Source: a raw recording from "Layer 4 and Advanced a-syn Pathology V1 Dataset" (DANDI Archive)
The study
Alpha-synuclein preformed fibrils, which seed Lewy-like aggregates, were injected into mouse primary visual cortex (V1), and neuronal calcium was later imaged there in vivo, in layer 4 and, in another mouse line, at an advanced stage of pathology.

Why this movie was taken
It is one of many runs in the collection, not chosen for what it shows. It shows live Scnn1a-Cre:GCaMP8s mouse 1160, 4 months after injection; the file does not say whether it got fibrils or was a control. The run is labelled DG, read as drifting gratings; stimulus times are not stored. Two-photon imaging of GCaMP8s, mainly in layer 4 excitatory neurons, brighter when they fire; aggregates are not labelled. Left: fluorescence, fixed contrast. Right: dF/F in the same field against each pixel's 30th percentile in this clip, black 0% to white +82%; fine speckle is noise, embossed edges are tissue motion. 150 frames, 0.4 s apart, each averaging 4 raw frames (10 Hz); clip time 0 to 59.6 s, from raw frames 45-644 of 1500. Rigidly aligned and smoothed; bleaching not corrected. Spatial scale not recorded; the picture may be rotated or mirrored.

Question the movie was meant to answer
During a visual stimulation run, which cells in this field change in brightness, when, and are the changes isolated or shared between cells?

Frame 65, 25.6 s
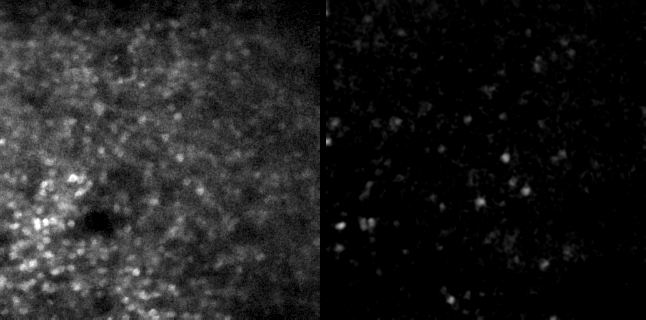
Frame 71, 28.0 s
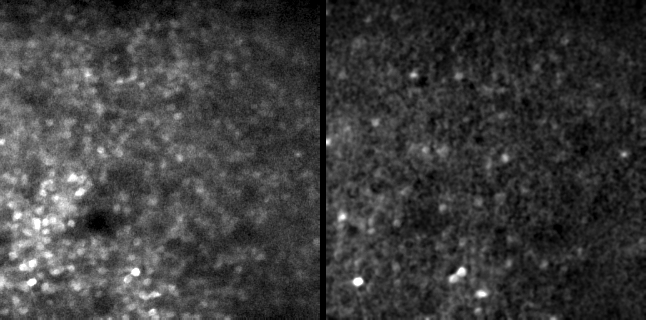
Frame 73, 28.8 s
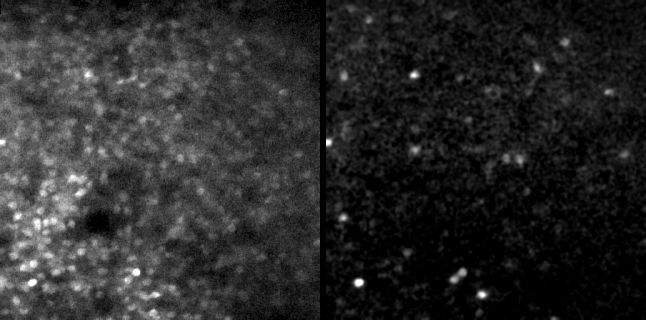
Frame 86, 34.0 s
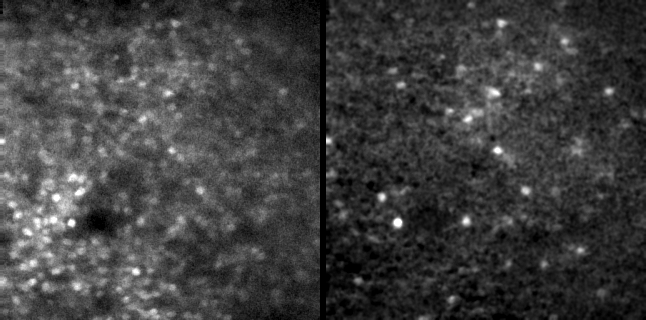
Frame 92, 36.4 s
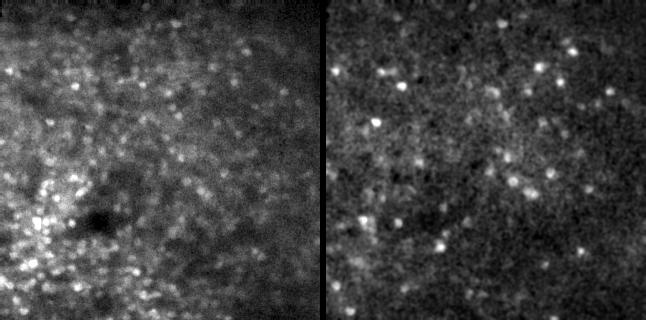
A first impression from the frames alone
A multi-cell group active around 25-35 s appears to re-form, in a similar rough order, around 49-54 s. Matching positions across the sheets suggests more than single cells refiring. A field-edge soma is lit from about 25 s and again at 49.2-50.4 s. Two deep-flank neighbours are bright at 28.0-28.8 s and again at 50.8 s. A soma between the flank and the distant cells peaks near 32 s and is bright again at 54.4 s. At 54.4 s that soma coincides with two other distant cells, the soma bordering the gap and a deep-flank cell, all of which were also active at 30-36 s. The notes record single-cell repeats, but not this ordered return at a lag of roughly 20-24 s. Repeated grating directions recruiting similarly tuned layer 4 cells would explain it. An intrinsic repeating sequence is a more speculative reading. Some members also fire at other times, and I picked the match by eye.

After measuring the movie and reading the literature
Cells re-fire, but no proven ordered group
Nine of eleven checked brain cells that lit at about 25-36 seconds lit again at about 48-56 seconds, but across the whole field such returns were no more common than chance, their order did not reliably repeat, and the cause cannot be told without the stimulus log.

The tests that would decide the cause, alignment to the stimulus log and the full recording, cannot be run. The test that would establish a group came out weak: after merging nearby ROIs, recurrence exceeds shuffle at one of four thresholds (p=0.037, 0.27, 0.18, 0.63).

What is seen is single cells firing twice. Of eleven somata measured at fixed positions, nine lit in 25-36 s and again, usually more weakly, in 48-56 s; seven of the eleven do so without also firing in between. The brightest deep cell and one touching its neighbour do not return.

Does the group re-form? Field-wide, 95 of 256 cells are active in the first window and 28 of them in the second, where chance gives 25.6. Selected frames look better: 31.6 and 54.4 s share nine cells against 2.4 expected. Such pairs were chosen from many, and the clip's best pair moves with threshold and baseline. Earlier p values were 0.05 before merging and 0.17 without tonically lit cells.

Does the order return? One onset measure says yes (rho 0.62, 28 cells). Peak time, centre of mass, strict onsets and a sequence score do not. I do not keep the order.

Why would cells return? Layer 4 cells respond widely to gratings (PMC7092962), so repeated directions are plausible. The field brightens every 4.0 s in five of five grating runs and not in the one spontaneous run, and the rhythm follows tissue brightness rather than an even leak. But the re-fire lags ignore that rhythm (vector strength 0.03, 17 cells), and bin-by-bin similarity above the same null also occurs spontaneously. The cause is therefore open: chance among slow firers with selection 50%, gratings 30%, ongoing ensembles 17%.

Elsewhere, recurrence holds at all thresholds in one of four other grating runs, the same mouse's; the spontaneous run passes at one threshold, like this movie.

Processing. Averaging four frames cannot create a second firing, but it blurs order below 0.4 s and may hide faster locking. The 30th-percentile baseline and 60 s excerpt affect which pair ranks best: a median baseline moves it. The excerpt leaves few repeats, so absence of a group effect is not proof of none. Residual motion is within 0.5 px.

Nearest opened paper: PMC8376248, recurring layer 2/3 ensembles. Nothing new is demonstrated here. The record reports no such analysis, and treatment is unknown.

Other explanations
1. Repeated grating directions re-recruiting similarly tuned cells: about 30%. For: 4.0 s field rhythm in 5 of 5 DG runs, 0 of 1 spontaneous, scaling with tissue brightness (r 0.79-0.93), 8 units in the dark gap vs 41 in bright tissue, against an even light leak; 4 s bins 33.7/53.7 and 29.7/49.7 s similar (r 0.25, 0.19; shuffle maximum 0.12), and lag 20 s highest here (z=5.6). Against: that null is permissive, the spontaneous run passes it (0.26 vs 0.16), and 24 s gives z=-1.9; raw 4 s block means are 0.17 for 29.7/49.7 but -0.06 for 33.7/53.7; re-fire lags ignore 4 s multiples (vector strength 0.03); events last 5-10 s. Somatic onsets cluster at 4 s only pointwise in the main movie (0.079; 95% level 0.057, corrected 0.097). That 4 s is one trial is inferred.
2. Intrinsic ensemble or arousal state: about 17%. For: no 4 s lock; similar measures in the spontaneous run. Against: no reliable group recurrence in this movie.
3. Truly ordered sequence: about 1%; 4 order measures against, 1 for (above).
4. Focus or motion: about 2% for the bright somata. Whole-population similarity does correlate with image quality (rho 0.32) and does not depend on the named cells (0.308, 0.313 without them), so it is not used. Bright somata persist for seconds among unchanged neighbours.

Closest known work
Nearest: PMC8376248 (passages opened): recurring ensembles in mouse visual cortex layer 2/3, spontaneous and grating-evoked, exceeding shuffles. Same: coactive cells returning, shuffle test. Different: layer 2/3, far longer recordings over weeks, known stimulus. What is left as new here: nothing demonstrated.
PMC7092962 (passages opened): about 90% of layer 4 cells respond to drifting gratings; no recurrence-order analysis.
PMC5519560 (passages opened): grating-driven neuropil more reliable than highly variable somata, layer 2/3; fits a steady field rhythm with patchy somatic return.
PMC8643497 (passages opened): fibril-seeded mice, somatosensory layer 2/3, more activity and higher correlations during whisking; no recurrence test.
PMC4338011 and PMC11015011: abstracts only.

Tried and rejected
- Circular-shift mean lag curve: z at 30 s is a half-length shift artefact.
- Far-pair null in a check (0.83): invalid, rolling joins first and last frames; replaced by reflected shifts.
- Template test: p<0.001, best match 32.4/52.8 s, lag 20 s highest. In favour, but carried by diffuse shared fluctuation (top 10 cells 0.14 of 0.308).
- Nuisance-regressed similarity: significant in all 6 movies, so not specific; in the main movie the best pair was 15.2/53.2 s and the A-B block averaged -0.096 against -0.046 for far pairs, against the claim.
- Cells rising at 54.4 s: 20 of 255, 10 of them active at 30-36.4 s, 5.5 expected, p=0.03; but the A pattern matched rises at 23.2 s better (0.30 vs 0.24).
- Trial-pair permutation: permissive.
- Edge soma first matched to a wrong ROI 11.7 px away, redone.
- Baseline and smoothing checks: median baseline moves the best pair to 15.2/43.2 s; no temporal smoothing puts it at 32.4/54.0 s; not tested against shuffle.
- Cannot be run: alignment to the stimulus log; the full 1500 raw frames; same cells in the spontaneous run.

